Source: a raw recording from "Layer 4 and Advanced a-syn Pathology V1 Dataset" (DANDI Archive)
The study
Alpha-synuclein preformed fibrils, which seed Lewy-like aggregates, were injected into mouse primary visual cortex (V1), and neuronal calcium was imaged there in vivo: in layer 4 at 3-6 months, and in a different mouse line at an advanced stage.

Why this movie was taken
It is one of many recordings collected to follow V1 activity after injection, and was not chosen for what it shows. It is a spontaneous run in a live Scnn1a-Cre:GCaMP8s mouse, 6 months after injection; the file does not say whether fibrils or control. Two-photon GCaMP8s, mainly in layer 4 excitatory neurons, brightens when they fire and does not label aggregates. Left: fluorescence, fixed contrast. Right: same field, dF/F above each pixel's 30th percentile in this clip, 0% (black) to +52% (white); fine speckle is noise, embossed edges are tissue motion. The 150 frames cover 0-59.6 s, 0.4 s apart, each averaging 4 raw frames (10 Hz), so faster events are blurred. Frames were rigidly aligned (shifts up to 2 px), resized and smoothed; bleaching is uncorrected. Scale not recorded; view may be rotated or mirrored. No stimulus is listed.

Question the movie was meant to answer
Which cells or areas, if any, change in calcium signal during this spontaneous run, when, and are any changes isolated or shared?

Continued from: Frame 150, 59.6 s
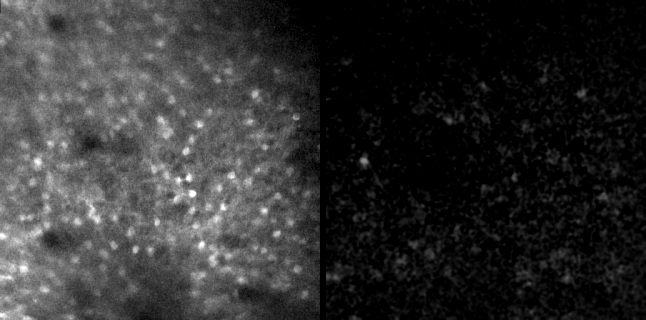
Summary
Layer 4 excitatory neurons receive thalamic input, excite one another and are restrained by local inhibition; spikes admit calcium, which brightens GCaMP8s. In this run, changing sets of single neurons fired against a neuropil signal that rose and fell repeatedly. About ten neurons were active at 0.0 s, mostly in the near half, and the leading ones dimmed while neuropil stayed raised to about 2.8 s. At 4.0-5.2 s a rise began in the lower far part and spread across the field, reaching the upper near part last. Broad rises of about 7-17% followed, among them 6.0, 8.0, 10.4-14.8, 20.4, 22.0, 25.6, 34.8, 43.2, 47.2, 53.2-54.0 and 56.0-57.2 s, separated by near-silence. Regional rises recurred in the lower far part (4.4, 24.4, 35.6-36.4, 45.2 and 48.4 s) and in the near half (17.6-18.8 and 38.0-38.8 s). Fluctuating thalamic or recurrent drive, perhaps with arousal, probably underlies many of these. Rises at 39.2, 46.0 and 50.0 s coincided with tissue movement and are weaker evidence. Some neurons fired brief bursts; others stayed raised for seconds, notably an upper cell (11-19 s), a near-half cell (from 46.4 s) and a far-side cell (about 48.4-57 s). By 59.6 s activity was weak.

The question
The movie answers this partly. Changes confined to single somata are clearest: neurons brighten and fade separately, as at 42.8 and 51.2 s, where a few stand out above dark surroundings. Shared changes also occur, and most of the variation in diffuse signal (about 80%) is common to the whole field. Some rises are confined to one region, and the event at 4.0-5.2 s travelled across the field in about half a second while the tissue stayed in register. At 10.8-11.6 s the signal also shifted from near to far half. Elsewhere no clear wave was seen, and 0.4 s steps hide faster spread. Vessel interiors, which hold no indicator, brighten in step with their surroundings, so part of the diffuse signal may be out-of-focus light or brightness change, and it cannot be placed in layer 4 alone. The first second and about 33.2, 39.2, 46.0, 46.8, 50.0 and 52.0 s are compromised by tissue displacement. Two other six-month clips, one from this mouse and one from another, show similarly large shared swings, but treatment is unstated in all of them. Neither the cause nor any effect of synuclein can be determined.

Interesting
1. The lower far part led or rose alone at 4.4, 24.4, 35.6-36.4, 45.2 and 48.4 s, and several of its somata were recruited at 47.2 s. At 4.4 s this territory was the origin of a spreading event. A group of neurons may share thalamic or recurrent input. Confidence is moderate for the recurrence, because the tissue was in register at most of these times, and low for the cause. In layer 2/3 of mouse V1, shared neuropil activity is coherent over at least 200 µm (PMC5519560). Longer, faster recordings with shuffled-timing controls, then retinotopic mapping, would test this.

2. Single neurons stayed raised for roughly 4-8 s while their surroundings were dark. This probably means repeated spiking, although slow calcium clearance is possible. Confidence is moderate for repeated firing and very low for any link to pathology. Targeted electrical recording, and bout lengths compared between fibril and control mice with post-mortem aggregate labelling, would test both.

3. Some somata peaked as neuropil fell, at 12.4-15.2, 20.8 and 54.8 s. Local spiking may be partly separate from shared dendritic and axonal input, or released as inhibition wanes. Confidence is low to moderate, since out-of-focus light and brightness changes alter both signals. Faster volumetric imaging with a calcium-insensitive reference, pupil tracking and labelled interneurons would help.

